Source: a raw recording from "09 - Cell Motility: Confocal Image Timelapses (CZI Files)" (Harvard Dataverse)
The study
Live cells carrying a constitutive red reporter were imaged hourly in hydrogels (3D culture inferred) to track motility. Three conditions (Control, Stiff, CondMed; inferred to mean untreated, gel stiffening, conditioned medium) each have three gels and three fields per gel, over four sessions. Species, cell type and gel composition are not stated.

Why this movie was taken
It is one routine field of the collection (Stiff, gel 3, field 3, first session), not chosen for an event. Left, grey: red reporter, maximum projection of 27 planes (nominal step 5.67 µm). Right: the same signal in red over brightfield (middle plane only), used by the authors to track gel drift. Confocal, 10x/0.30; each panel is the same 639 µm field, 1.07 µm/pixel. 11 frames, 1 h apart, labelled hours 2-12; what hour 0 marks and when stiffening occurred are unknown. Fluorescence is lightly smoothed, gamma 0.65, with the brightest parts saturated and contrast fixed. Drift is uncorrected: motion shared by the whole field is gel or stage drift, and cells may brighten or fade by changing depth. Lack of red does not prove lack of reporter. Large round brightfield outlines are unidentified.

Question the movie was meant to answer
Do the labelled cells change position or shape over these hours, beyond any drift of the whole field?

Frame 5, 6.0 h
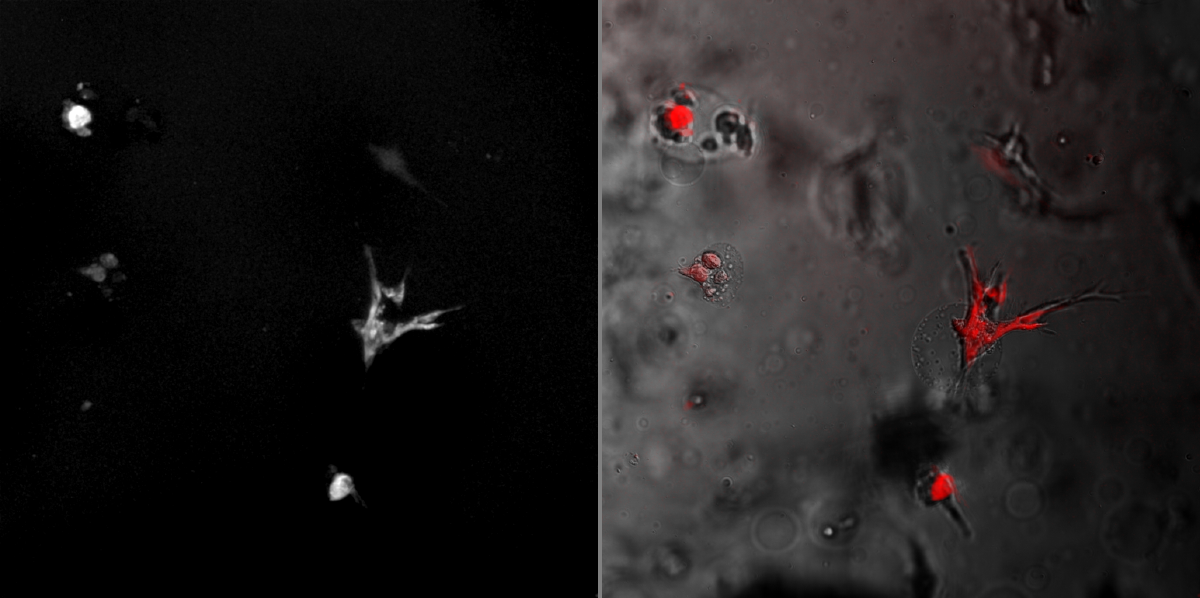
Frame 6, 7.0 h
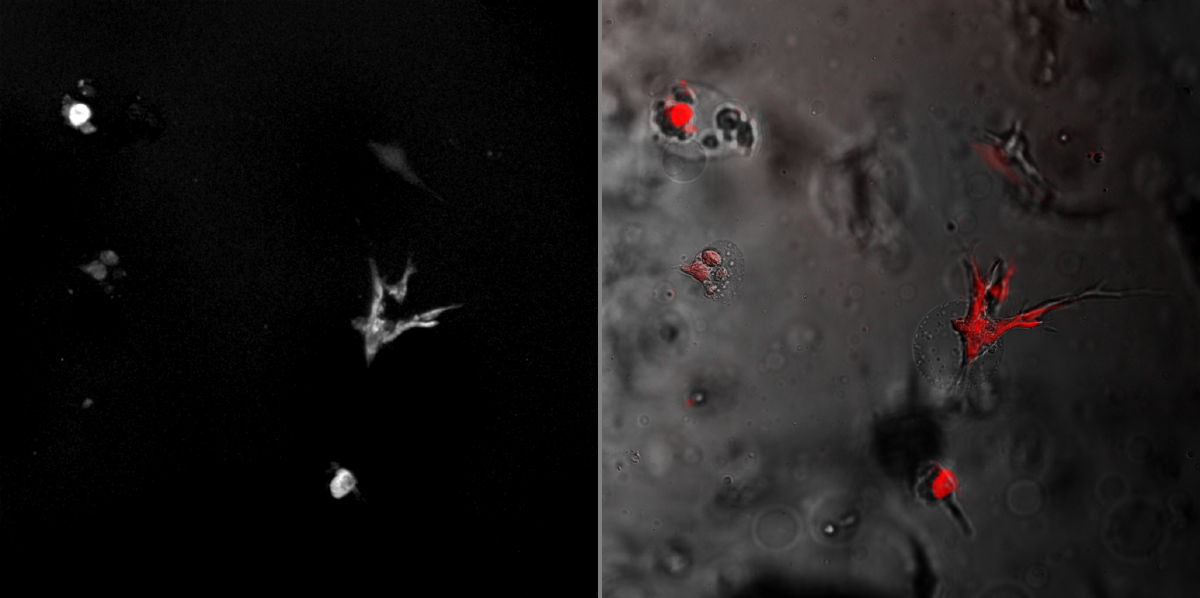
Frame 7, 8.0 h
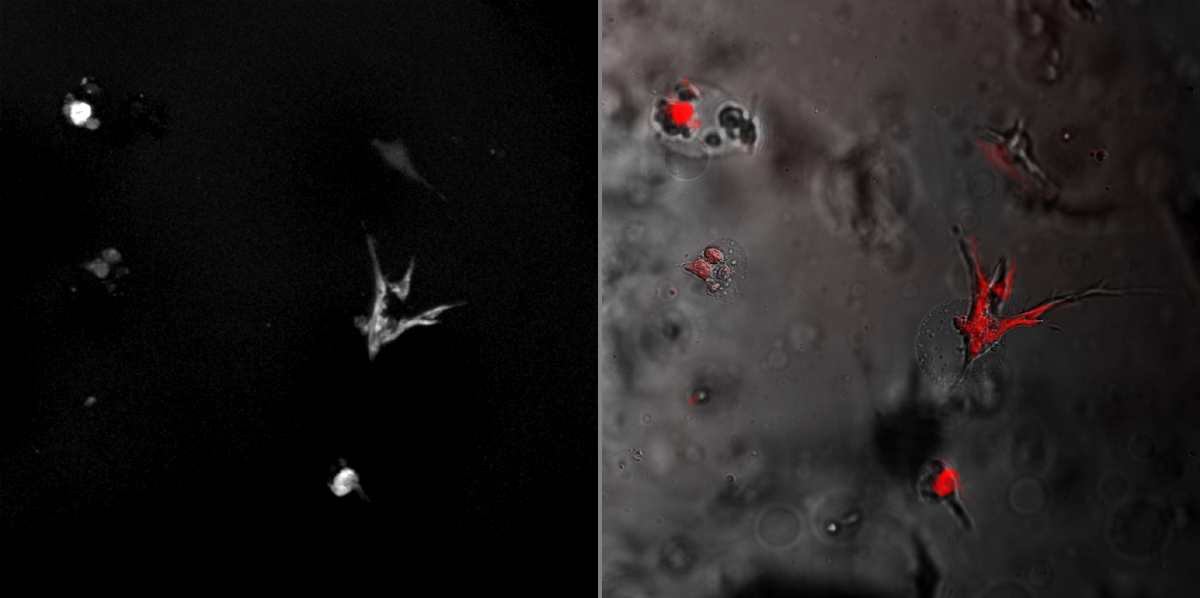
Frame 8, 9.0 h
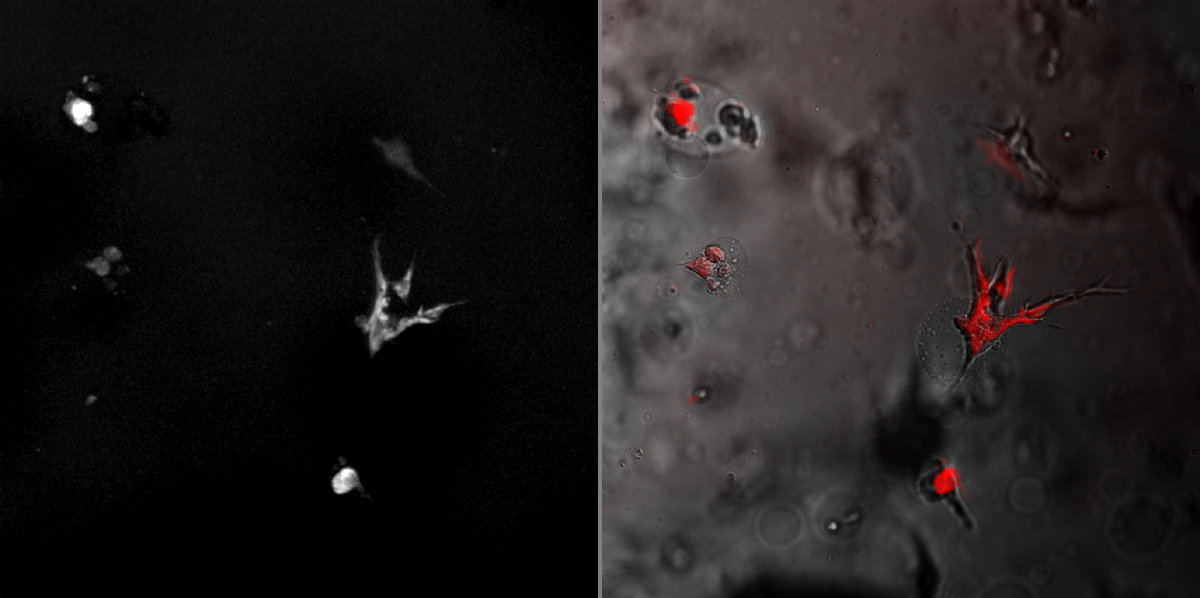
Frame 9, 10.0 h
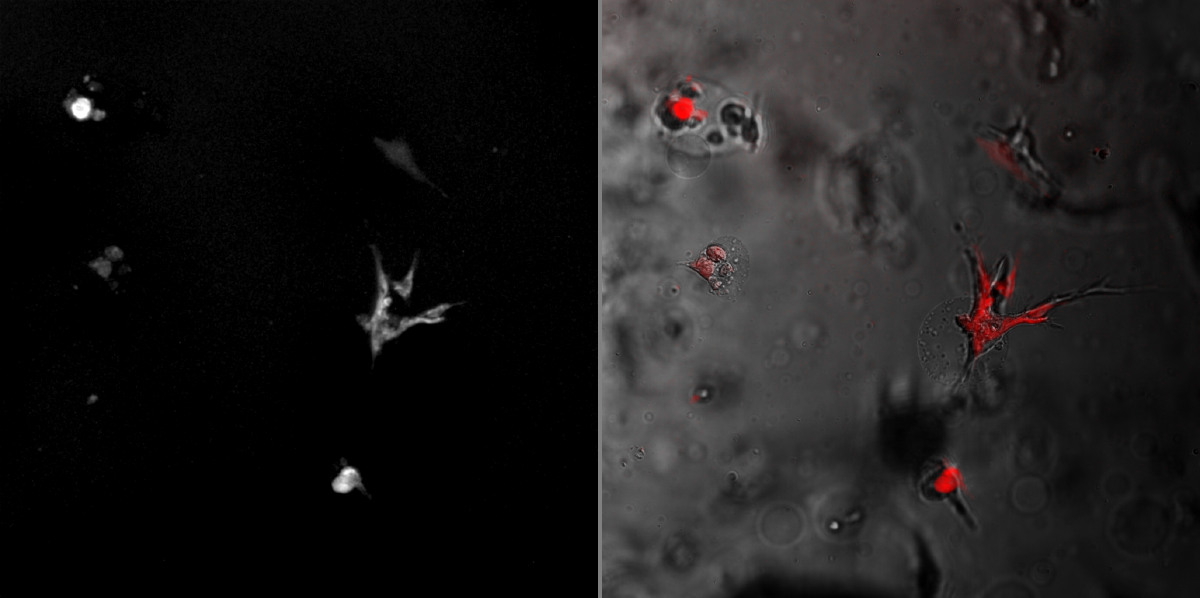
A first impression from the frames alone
The cell leaves a reporter-bearing knob behind, appears to tug it, then reaches it again, after which the knob is gone. Frames: when the upper arm retracts by about 30 µm at hour 6, a dark knob with a fleck of reporter stays at its old end. At hour 8 the knob shifts about 5-6 µm toward the returning arm, and at hour 9 it settles back about 2 µm. At hour 11 the arm reaches the knob's place, and no separate knob is visible then or at hour 12. Known: retracting cells can leave membrane fibres and fragments that stay attached to matrix. Inference: the knob is a tethered piece of the cell that was pulled on and then rejoined or taken up. Hourly projections do not exclude overlap by the arm, detachment or loss of focus.

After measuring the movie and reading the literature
Cell arm rejoins a labelled bead it left
In one cell, an arm withdrew from a small bead carrying the cell's own label, the bead jumped toward the arm when it came back, and after the arm reached it again no separate bead was visible.

A branched cell in a gel has one upper arm that shortens and lengthens over ten hours. Ahead of it lies a dark round knob with a fleck of the cell's own red label. Raw z-planes, which would show a tether or fusion, are not available, so the cause is untested. The evidence is one knob in one cell, in one of six movies viewed.

Most of the described motion is real. The arm withdraws about 35 µm between hours 5 and 6, leaving the knob and its fleck isolated through hour 10 (7 to 13 background SD). When the arm returns at hour 8 the knob moves 5.5 µm toward it, then 1.7 µm back. All seven neighbouring gel patches, including a ring about 15 µm away, move less than 0.7 µm. The fleck's offset from the knob resembles that of the arm's label from the arm, suggesting similar depth.

Two parts of the story change. The knob was not left behind for the first time at hour 6: it was already separate and labelled at hour 2, and the arm had joined it by hour 3. And at hour 11 the knob is not simply covered in place: the dark end sits about 8 µm further in and is still recognisable. Only at hour 12, when the arm ends in a flat fan, is the bead gone.

I also tested whether the knob moves in step with arm growth. All three large advances coincide with inward steps, but one inward step has no advance, and only the hour-8 jump has the knob separate both before and after. The correlation holds for three tip thresholds and fails for a fourth. I do not claim it.

The best reading is a swelling of the cell on a thin persistent filament, along which thick cytoplasm withdraws and returns (about 0.6). Merging of its contents is weaker (about 0.35). Against a tether, no labelled thread is seen at any of six hours apart; a faint brightfield thread shows at three. A gripped foreign particle remains possible: a control movie has a static, unlabelled dark bead at an arm tip, while another control shows an arm draining to a fibre with flecks. Projection or drift is unlikely to make the hour-8 jump, but overlap, detachment or depth change could make the loss.

None of five other movies shows the cycle. The record reports nothing of this kind. The nearest paper opened shows fibre swellings that shrink back, and model swellings that move (PMC9950420); reuse of retraction fibres after division is known (PMC7614879). What remains is one three-dimensional example of an arm meeting its own knob again: a new case of a known kind.

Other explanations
1. Foreign particle or debris gripped by the arm and smeared with membrane. For: dark, round and constant over h2-h11; Control Gel1 has a similar unlabelled bead at an arm tip. Against: no bead at h12. About 0.25.
2. A continuous varicose arm whose neck is too thin to see, so nothing was left. It overlaps with the best explanation and fits the knob's presence at h2; the data cannot separate them.
3. Projection, focus or overlap. Unlikely for the h8 jump: it is in single-plane brightfield and in projected fluorescence, and gel patches stay. Possible for the loss: overlap by the arm, detachment or a depth change in a projection with one brightfield plane. About 0.05 for the jump, 0.25 for the loss. The apparent labelled gap may also come from display clipping.
4. Gel contraction. The ring about 15 µm away and six other patches do not follow. Under 0.05, though very local strain is open.

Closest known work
Nearest, opened: PMC9950420 (passages). Same: swellings on retraction fibres grow or shrink back, and in model tubes can move along the tube. Differs: 2D, faster in the model tubes; rejoining by a returning arm was not in the passages read.
Opened: PMC7614879 (passages): daughter cells respread along retraction fibres anchored at their tips. Same: reuse of fibres. Differs: after division, 2D.
Opened: PMC2764386 (passages): fibroblasts in 3D collagen extend and retract arms and pull fibres inward. Differs: the load is collagen, not a labelled knob.
Opened: PMC3857815 (passages): in synthetic gels protrusion fragments detach and move independently, and secondary protrusions retract into the rear. Rejoining of a fragment was not in the passages read.
Opened: PMC7617726 (passages): migrasomes end by release, rupture or uptake by recipient cells.
Not opened: PMC10431708 (abstract): anchored fibroblast membrane tracks engulfed by cancer cells.
What is left as new: one example in a 3D gel of an arm returning to its own labelled knob, with the knob moving to meet it.

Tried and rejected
- 'Reeled in mainly while the arm lengthens': dropped as a claim. With corrected h2 drift the three largest knob steps are no longer the three arm advances, two of three are confounded by contact, and one of four thresholds gives no significant correlation.
- Fleck detector with arm in its background: replaced by a check.
- Whole-field drift, then a two-speck reference: both off at h2; replaced by six patches.
- Wide template search locked on the arm; local search used.
- Fluorescent thread in the gap: not found, though the same image shows arm and fleck; clipping limits sensitivity.
- Searches 20 and 22 gave no report of a cell rejoining its own knob.

